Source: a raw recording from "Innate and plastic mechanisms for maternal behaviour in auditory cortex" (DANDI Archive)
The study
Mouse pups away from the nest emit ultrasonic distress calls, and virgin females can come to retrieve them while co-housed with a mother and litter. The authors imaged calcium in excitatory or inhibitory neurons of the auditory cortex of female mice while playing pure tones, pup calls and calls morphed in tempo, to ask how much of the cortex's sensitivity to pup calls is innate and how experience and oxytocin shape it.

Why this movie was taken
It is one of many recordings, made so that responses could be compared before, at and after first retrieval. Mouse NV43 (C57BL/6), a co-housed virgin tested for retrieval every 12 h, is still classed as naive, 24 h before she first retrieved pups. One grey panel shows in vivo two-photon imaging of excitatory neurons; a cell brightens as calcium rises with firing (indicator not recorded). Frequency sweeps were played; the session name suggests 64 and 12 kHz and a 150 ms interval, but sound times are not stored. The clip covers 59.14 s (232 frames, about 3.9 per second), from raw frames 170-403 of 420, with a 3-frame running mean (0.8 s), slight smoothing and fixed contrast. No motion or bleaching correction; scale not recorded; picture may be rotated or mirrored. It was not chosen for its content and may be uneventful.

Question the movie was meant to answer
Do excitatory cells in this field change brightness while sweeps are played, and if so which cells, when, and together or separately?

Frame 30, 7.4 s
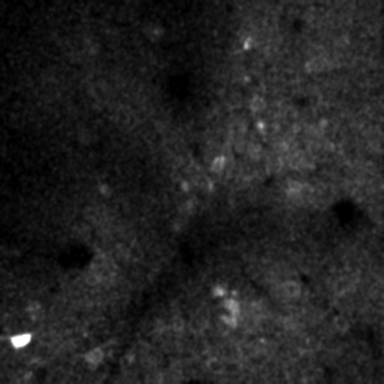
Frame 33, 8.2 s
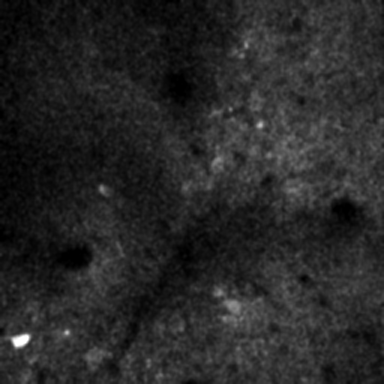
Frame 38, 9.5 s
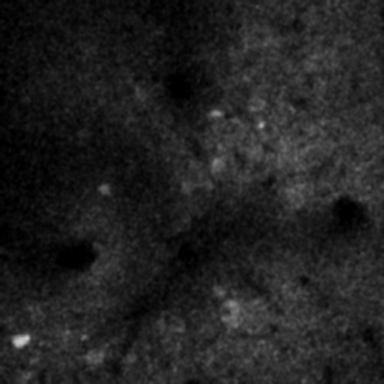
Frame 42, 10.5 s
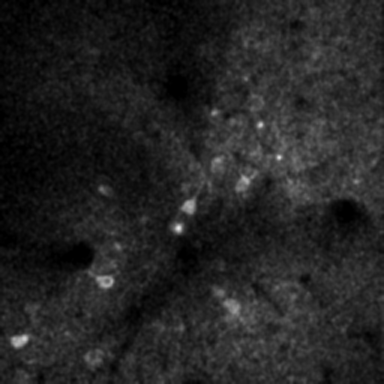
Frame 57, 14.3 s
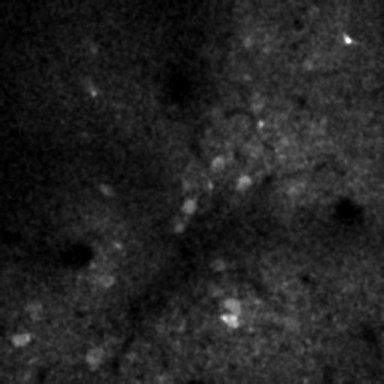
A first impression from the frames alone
Strong somatic bursts avoid the neuropil rises, and active cells are declining at every rise. The notes and frames show active cells losing signal at each rise: trio and edge soma near 8.4 s, nearer trio cell near 18.6 s, touching pair near 28.8 s, lone cell near 39.1 s, touching pair near 49.4 s, lone cell and farther pair cell by 59.1 s. New bursts mostly begin in the gaps. The notes call these cells uninvolved. Inference: the common input may actively suppress ongoing firing, for example by recruiting inhibition, with firing resuming later. That is different from indifference, and bears on excitation and inhibition in auditory cortex. Cells spend much of the clip decaying, so six coincidences could be expected.

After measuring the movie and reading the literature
Most cells start no bursts during cortical glow
In one mouse's auditory cortex a field-wide glow rose about every 10 seconds, probably after each sound, and during the two seconds of each rise 25 of the 28 measured cells and processes started almost no new bursts (3 of 131), while three others lit up with the glow.

What is missing comes first. Sound times, inhibitory cells, behaviour and the rest of this recording are not available, so neither the cause of the pause nor its generality could be tested. The one available test of active suppression, faster decay during rises, showed no difference. The pause did not clearly repeat in five other movies, though none used sweeps.

What is seen is one clip of one mouse. Every 10.24 s the neuropil brightens by about 12-16% for some 2 s, five full times. The rise starts near raw-frame multiples of 40, which fits a fixed sound schedule; that it is sound-evoked is inference. In 25 of 28 hand-placed ROIs, 3 of 131 burst onsets fall in the rise windows, where about 25 are expected; 22 of these ROIs have none. Three other ROIs follow the rises and were set aside after being seen; with them the count is 14 of 146 against 27.7.

The deficit survives merging synchronous onsets (3 of 60 against 11.4), keeping one ROI per correlated group (3 of 118) and dropping any rise. With a 40-frame period the common-shift test cannot go below 0.025, and these subsets lie at 0.025-0.05. Seven onsets lie one frame before the window; including that frame gives 10 of 131. Automatic ROIs give a milder effect: strong ones fall to 0.52 of expected and weak ones rise to 1.68.

Could processing produce it? The 3-frame mean blurs onset by about a frame, which matters for those seven onsets but cannot empty a 2 s window. The pause appears with no neuropil subtraction, and injected transients are recovered equally in rises and gaps. The excerpt supplies only five full rises. Clipping affects the peaks of the near trio cell and edge cell. Motion, focus and light leak are small.

The first reader's wording needs narrowing. The pause is not special to strongly bursting cells, since less busy ROIs pause too (2 of 51 against 9.7). Its five named somata alone are not significant, one of them bursts inside rise 5, and 'all active cells fall' is true (31 of 31) but weak evidence because 79% fall at any phase. Resumption after the rise is not a proven rebound.

Nearest known is PMC2214813: sounds raise firing in some auditory cortex neurons and suppress background firing in neighbours. New here is only a mouse calcium case beside a neuropil rise. The source paper could not be opened.

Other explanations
1. Withdrawal of drive or a state change at the sound (arousal, movement, end of spontaneous population bursts), without added local inhibition. For: four neighbouring cells burst as a group (correlation over 0.6). Nothing excludes it. About 40%.
2. Chance, with few cycles and cells that decay much of the time. For: common-shift p cannot go below 0.025, several subsets reach only 0.05-0.125, no repeat in 5 movies. Against: random windows about 0.0001, merged onsets still 3 of 60. About 15%.
3. Bursts that begin with the sound, then a refractory gap. For: 7 onsets one frame before the window. They are too few to explain all five rises in 25 ROIs. About 5%.
4. Neuropil subtraction, masking, focus or light leak: opposed by no-subtraction result, injected transients, dark vessels and sub-pixel motion. Under 5%.
5. ROI selection: makes the effect look larger (0.12 against 0.52 of expected), and excluding followers was post hoc; affects size, not existence.

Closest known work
Nearest: PMC2214813 (opened by passages). In unanaesthetised rat auditory cortex, cell-attached recordings show sounds, including FM sweeps, raising firing in some neurons and suppressing background firing in others close by. Left as new: only the mouse calcium case, with a roughly 2 s pause seen alongside a neuropil rise.
PMC7616379 (passages): in barrel cortex sensory-evoked inhibition preferentially suppresses non-coding neurons; differs in area, task and photostimulated activity.
PMC5128782 (passages): ultrasound suppresses low-frequency auditory cortex more in experienced mothers; multiunit.
PMC5519560 (passages): V1 neuropil responds more reliably than neighbouring somata; no suppression claim.
PMC12685297 (passages): boosting co-tuned cells lowers other co-tuned cells' tone responses.

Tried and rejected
Active suppression by decay rate: no difference. Special role of the strongest cells: not supported, less busy ROIs pause too. Rebound: not significant. All 31 active cells falling: not significant alone. Named five somata alone: rank 0.125. Pooled automatic ROIs gave the opposite sign, 1.3, because weak patches and followers dominate. Repetition in other movies: none clear.

